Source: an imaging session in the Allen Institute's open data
# The neuron that earned the water was not the one the task engaged

For seventeen minutes, one neuron in a mouse's motor cortex controlled a water spout. It earned 30 rewards in 70 trials, yet it showed no sign of learning. It fired occasional bursts, about as often as it had at rest.

Eleven other cells, which had no control over the spout, followed the task closely. This group became active when the spout moved and dipped when water arrived. It answered the start of a trial mainly if the previous trial had been rewarded. On those same trials, the neuron that controlled the spout burst at a third of the rate it reached after a failure. Success was thus followed by the wrong activity, though one mouse and 21 cells can only suggest the reason.

## The circuit and the task

Layer 2/3 of primary motor cortex is a network of interconnected excitatory and inhibitory neurons. The excitatory cells combine input from sensory cortex, other frontal areas and the thalamus, and pass the result to the deeper neurons that command movement. A brain-computer interface asks whether reward can single out one cell in this network and make it fire more.

The mouse was a one-year-old female, held by the head, whose excitatory neurons made the slow calcium indicator GCaMP6s. A two-photon microscope followed 21 hand-picked cells 125 micrometres deep, near the top of layer 2/3, about 19 times a second. One was the conditioned neuron. Each trial waited for this cell to be quiet; then the spout returned to its far position and a sound cue was given. Whenever the cell's fluorescence passed a threshold, the spout stepped toward the mouth, faster for brighter signals. Eleven steps, about 6 mm, within ten seconds made a hit, and a lick then released water. Anything less was a miss. About three minutes of rest were recorded beforehand. The mouse's earlier training is unknown.

Mice usually learn this task within minutes. In the published account, conditioned neurons raised their activity 2.2-fold on average by the fortieth trial, while most surrounding cells changed little (Daie and colleagues, 2026, bioRxiv preprint). Those neurons were deliberately chosen for responding weakly to the start of a trial, so this one's initial detachment from the task may be by design.

This session had one unusual feature. After every trial, imaging went dark for 1 to 3.7 seconds, typically 2.5, in a period reserved for stimulation with blue light. The records do not give the light's power or say whether any cells were sensitive to it.

Activity below is given in noise units: fluorescence above a cell's own baseline, divided by the noise in a single frame. A burst is a calcium transient of at least four units, which probably reflects several spikes.

## 1. An ensemble exists before the task, and the conditioned neuron is outside it

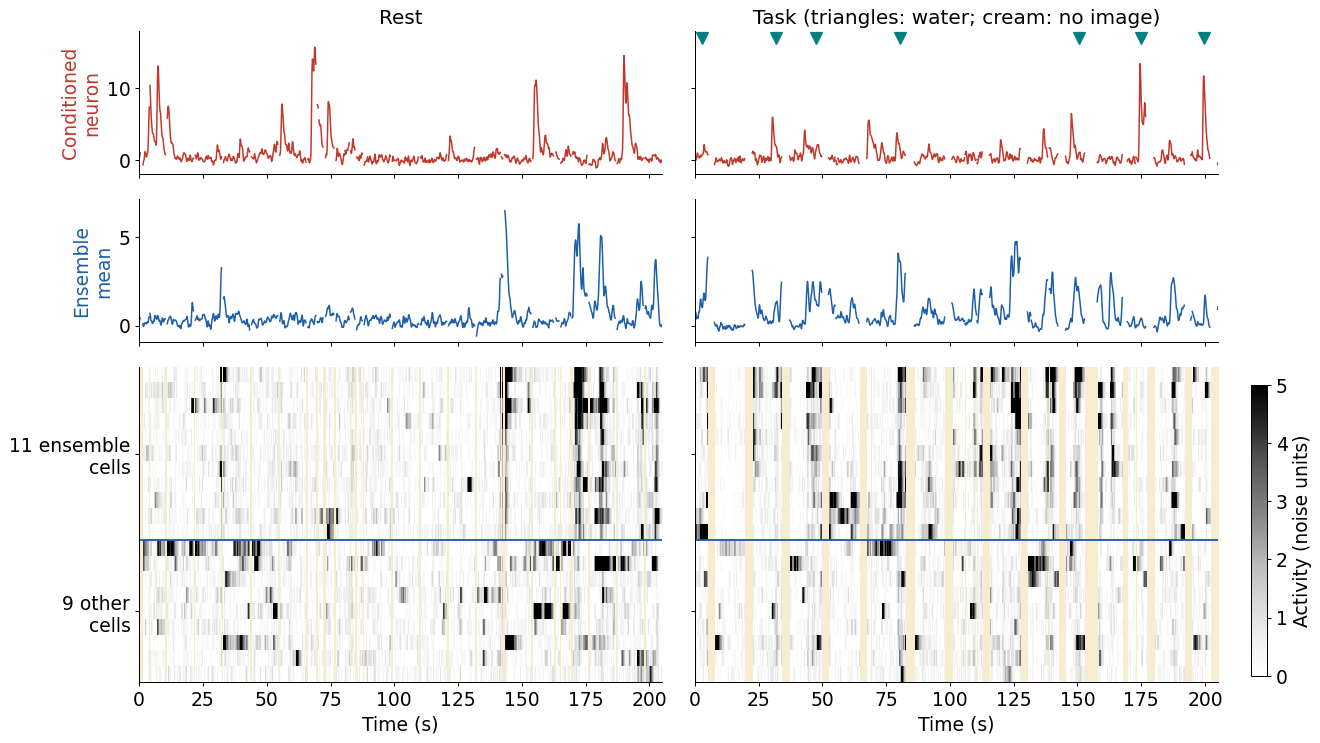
At rest, 11 of the 21 cells stayed quiet for long stretches and then, about six times, became active together for a few seconds. I call them the ensemble, though membership is a matter of degree. Their average pairwise correlation was 0.45. The conditioned neuron burst at other moments, and its average correlation with the ensemble's members was −0.05.

The task kept this arrangement and used it more often. Ensemble events rose from 1.9 to 6.0 a minute. The members, identified from rest alone, still correlated at 0.31, while the conditioned neuron's correlation with them stayed near zero, at 0.04. Across all 210 pairs of cells, coupling at rest predicted coupling in the task (r = 0.76).

The ensemble probably accompanies body movement. During the task its activity tracked tiny displacements of the brain along one axis (rank correlation 0.59), and such displacements typically occur when a mouse shifts its posture or moves its face. Movement-related activity is known to be widespread in the mouse brain and strong in motor regions (Wang and colleagues, 2025, Nature Neuroscience). No video was available here, so the movement itself is an inference.

Image motion is unlikely to have manufactured the ensemble. Ninety-five percent of sampled displacements were under 1.4 micrometres sideways and 2.4 in depth, far smaller than a cell, and the members still correlated at 0.29 when the image was nearly still. Background glow from surrounding fibres probably explains only a part: removing the signal shared with the nine other cells left the correlation at 0.26. The likelier cause is a common input that reaches these eleven cells and largely misses the conditioned neuron.

## 2. The conditioned neuron did not raise its activity

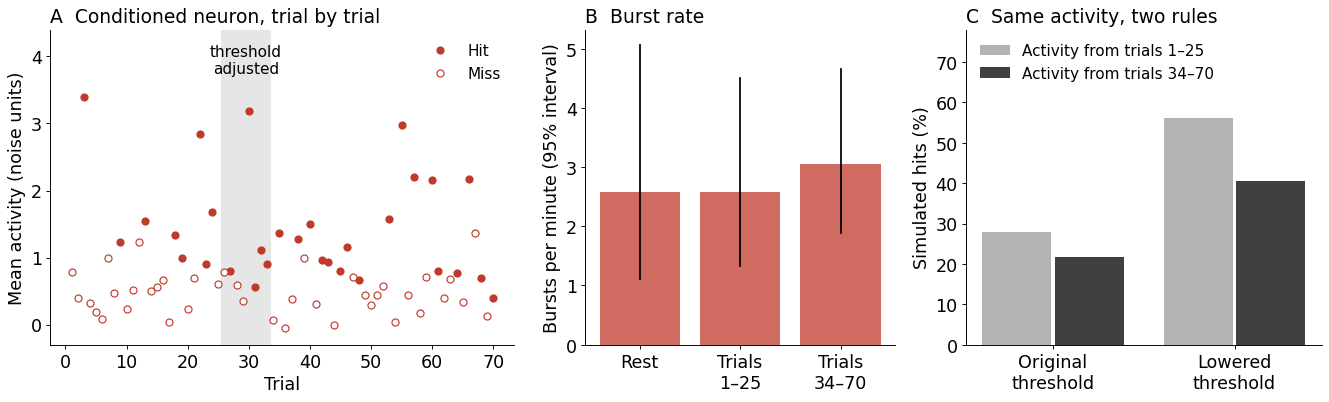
The conditioned neuron really did drive the spout. Steps followed its fluorescence within about 60 milliseconds, and one of its bursts preceded 24 of the 30 hits but only 5 of the 40 misses. A typical burst during a trial moved the spout eight of the eleven steps.

Those bursts did not become clearly more common. The cell produced 2.6 a minute at rest, 2.6 in the first 25 trials and 3.0 in the last 37. They were no more frequent when they could move the spout than between trials (3.0 a minute in both). They did not grow either: the median was 10.7 units at rest, 6.9 early in the task and 6.5 late. With so few bursts, even a doubling of rate could be missed, but the cell's mean activity also showed no trend across the 70 trials (rank correlation 0.01).

The hit rate nevertheless drifted up, from 32% in the early trials to 46% in the late ones, a difference within chance (p = 0.3). In between, the threshold had been lowered from about 2.5 to 1.8 noise units above baseline. That change is enough to account for the gain. Played through a model of the spout that reproduces 67 of the 70 real outcomes, the early activity would have scored 56% under the easier rule, or 40% after allowing for a slow dimming of the cell. The late activity would have scored 22% under the original rule, an underestimate because hits ended trials early. Even the resting activity, matched for baseline brightness, would have scored about 35% under the easier rule.

The easier rule also made the feedback less informative. Steps taken while the cell was essentially quiet, presumably triggered by measurement noise, rose from 18% to 40% of all steps. Spontaneous bursts and some noise could have earned most of this session's rewards.

## 3. The ensemble follows a burst only when the spout moves

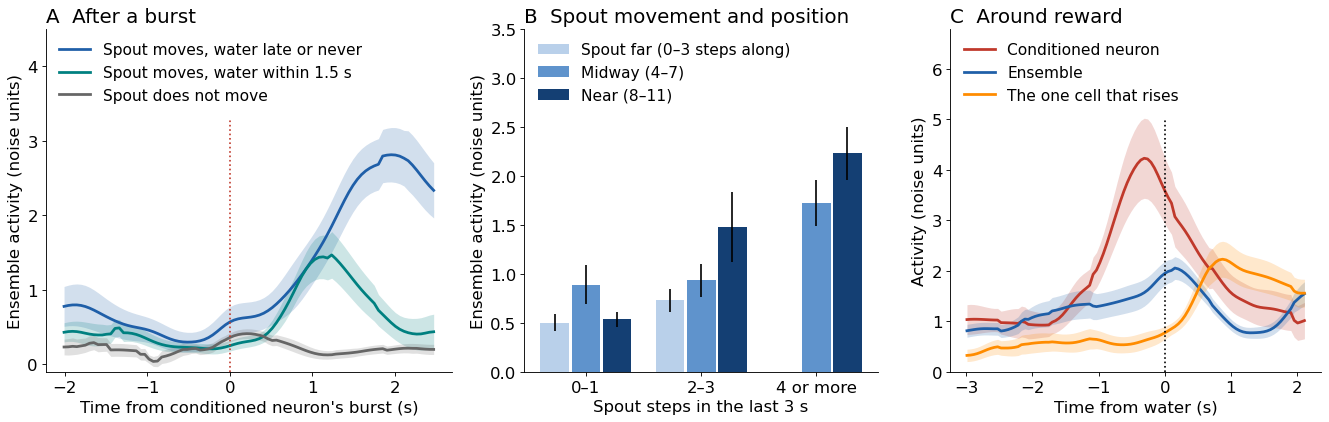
Although the two were uncorrelated moment by moment, the ensemble reliably followed the conditioned neuron during trials. It rose after 25 of the 26 bursts whose onset could be seen, by 1.24 units on average. Comparable moments in other trials, matched for elapsed time, spout position and previous outcome, gave a rise of only 0.18. The ensemble reached half its response about 0.7 seconds after the burst began (panel A; shading shows standard errors).

This could be mistaken for one neuron recruiting its neighbours through synapses. Bursts that moved nothing argue otherwise. Ten bursts before the task, about twice as large as those in trials, were followed by a change of −0.08 units. Four bursts between trials, when the spout could not advance, were followed by −0.06. Water and tongue contact were not needed: the ensemble also rose after every trial burst that was followed by no lick within two seconds.

The path from the conditioned neuron to the ensemble therefore probably runs outside the brain. The cell bursts, the spout moves, the mouse feels or hears it, and the ensemble takes part in her reaction. The long delay fits that route much better than a local connection.

Nor did the ensemble lead the bursts. In the 1.5 seconds before one, it was quieter than at comparable moments (0.37 against 0.68 units, one-sided p ≈ 0.01). The conditioned neuron tended to fire during lulls.

## 4. The ensemble follows the spout's movement and pauses when water comes

The ensemble depended more on whether the spout had just moved than on where it was (panel B). Leaving aside the first three seconds of each trial and any moments of licking, it averaged 0.56 units when the spout had taken at most one step in the past three seconds, 0.87 after two or three steps and 1.96 after four or more. It was also more active with the spout near, but a near spout had usually just moved. In held-out trials, recent steps explained 22% of the ensemble's variance, position alone 12%, and both together still 22%. In the four trials where the spout stalled close to the mouth, the ensemble sat at about 0.5 units. This looks like a reaction to the advance itself, which nearness may modestly strengthen.

Water appeared to cut the activity short. When a burst brought water within 1.5 seconds, the ensemble started to rise just as it did when water came late or never (1.27 against 1.30 units). About a second later the two cases had separated, to 0.62 and 2.59 units (p = 0.0003). A burst that left the spout short of its goal thus produced much more ensemble activity than a burst that succeeded at once.

Across all hits, the conditioned neuron peaked shortly before the water and the ensemble peaked at about the moment of delivery (panel C). Within 1 to 1.5 seconds the ensemble had dropped from 1.94 to 0.76 units, falling on 28 of 30 hits; equally strong activity without water fell only to 1.5. Meanwhile the mouse licked about seven times a second, so these cells are not simply driving the tongue. Nineteen of the 21 cells declined, and just one rose, from 0.87 to 1.99 units. So broad a decline may include some shared background or a slight shift of focus during drinking, and the slow indicator cannot distinguish inhibition from a loss of drive.

The pause was brief. Two seconds after the water, as licking slowed to about five a second, the ensemble had rebounded to 1.52 units. My reading is that it belongs to the mouse's reaction to the spout, such as reaching or bracing, which is suspended during steady drinking.

## 5. The ensemble answers a new trial mainly after a success

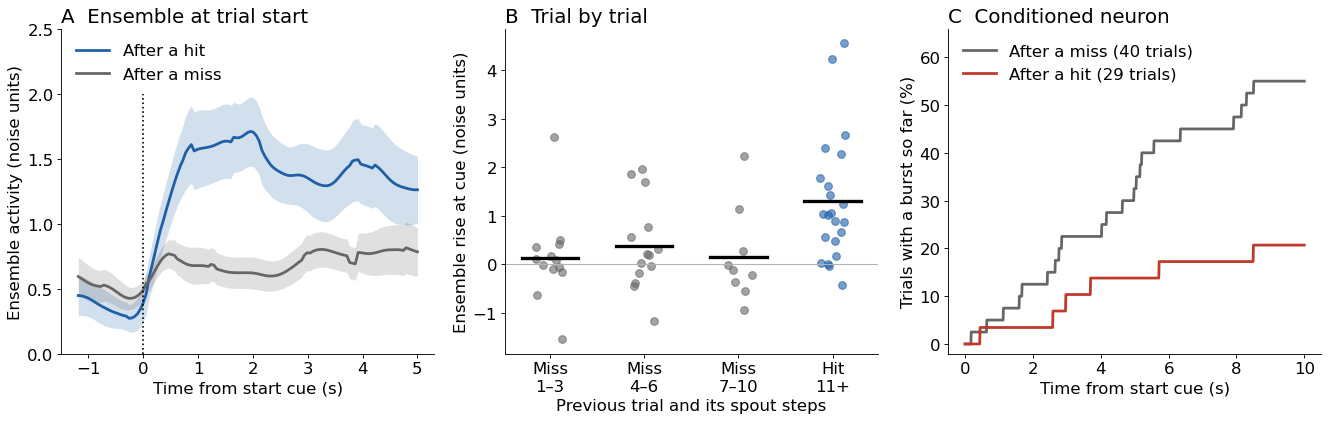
The start of a trial, when the spout withdrew and the cue sounded, had very different effects depending on what had happened before. After a hit, the ensemble rose by 1.26 units, reaching half height in about 0.3 seconds and staying raised for several seconds. After a miss it rose by only 0.20 on average (difference p = 0.0005), although about one such trial in six drew a clear response. Eight of the 21 cells showed the difference individually. The gap was about 1.7 units in the first half of the session and 0.6 in the second.

This was not leftover calcium from the reward, which had come about seven seconds earlier. Just before the cue, the ensemble was no more active after hits than after misses (0.30 against 0.48 units). Whatever carried the previous outcome was largely invisible in the ensemble's average until the new trial began. The response then reused the resting pattern: the cells most active in spontaneous events responded most to the cue (rank correlation 0.67).

One simple explanation is that the spout has farther to withdraw after a hit, and so makes a stronger stimulus. The misses lean against a graded effect of distance. Near misses, which left the spout 7 to 10 steps along, were followed by an average rise of only 0.20 units, though there were just nine to measure and two drew a response (panel B).

Two other explanations remain. A reward may leave the mouse briefly more eager, so that the next cue launches an attempt. Alternatively, she may react to losing a spout she has just been drinking from. Her posture may differ too: the brain shifted about half a micrometre during drinking and had not yet settled back just before the next cue. The effect need not be a memory stored in motor cortex itself.

## 6. The conditioned neuron bursts less after a success

Reinforcement should make a rewarded event more likely. From one trial to the next, the conditioned neuron did the opposite (panel C). It burst in 22 of 40 trials that followed a miss, but in only 6 of 29 that followed a hit. The rates were 4.3 and 1.4 bursts a minute (p = 0.006 against shuffled trial order), on either side of its resting rate. The difference survived somewhat looser and stricter definitions of a burst and had the same direction in both halves of the session. Performance leaned the same way, with 53% hits after a miss and 31% after a hit, although that gap alone could be chance (p = 0.09).

Most hits contained a burst, so the cell may simply have needed time to recover. Two observations lean against this without excluding it. At rest it twice burst again within five seconds. Among trials that began within 15 seconds of an earlier burst, it fired in 5 of 10 after a miss and 4 of 24 after a hit (p ≈ 0.1).

Another possibility is that the conditioned neuron prefers a quiet state, and that reward puts the animal into an active one. That would explain both the lull before its bursts and their scarcity after success. One result counts against the simplest version, in which the ensemble suppresses it through local inhibitory cells. Among trials with the same history, the ensemble's early activity did not predict whether a burst would come. Both may instead answer to a third influence, such as arousal. This effect was found by exploration and rests on 28 bursts, so it needs confirming in other sessions.

## 7. The dark period left no clear mark of stimulation

If light had strongly excited these cells, the slow indicator should still have been bright when imaging resumed. No cell showed a reliable increase across the dark periods that followed misses. The ensemble came back quieter, falling from 0.96 to 0.52 units (p = 0.02), which may only reflect the end of the trial. The conditioned neuron rose from 0.38 to 0.99 units, but too inconsistently to rule out chance.

In eight dark periods given before the task, the ensemble was strongly active only after the first, as might happen if a novel event startled the mouse, and the conditioned neuron was raised after two. The dark period ended about two seconds before the next cue after hits and misses alike, so its timing does not explain the effects of the previous trial. Still, every trial had one. An effect of light on plasticity, including a role in the failure to learn, cannot be excluded.

## What this suggests about learning

This session shows a sequence. The ensemble is quiet, the conditioned neuron bursts, the spout moves, the ensemble rises, and water arrives near the ensemble's peak. On the next trial the ensemble usually comes back at once, and the conditioned neuron mostly does not.

Other work indicates that existing patterns of coactivity limit fast learning. Monkeys quickly master interfaces that use their motor cortex's usual patterns and struggle with those that do not (Sadtler and colleagues, 2014, as discussed by Wärnberg and Kumar, 2019, PLoS Computational Biology). Modelling and data from visual cortex suggest that neurons weakly coupled to their population have less changeable responses (Sweeney and Clopath, 2020, eLife). A conditioned neuron outside the ensemble may be a hard target on both counts, although the published neurons also began with weak responses to the cue and typically learned.

Poor timing of the reward cannot be the whole story. In the last second before water, the conditioned neuron stood 2.2 standard deviations above its usual level, more than any other cell, and the ensemble only 0.5. But about half of the rewarded bursts preceded their water by 1.5 to 5 seconds. My guess is that on those trials the mouse's reaction to the spout took some of the credit. She would then repeat a useless action, and perhaps leave the quiet state in which the useful cell fires. The ensemble's response to the cue did not strengthen over the session, so the evidence supports at most a brief carry-over, with no sign of a growing habit. The idea makes a testable prediction: conditioning a member of the ensemble should make hits come in runs, because each reward would prime the very cell needed for the next.

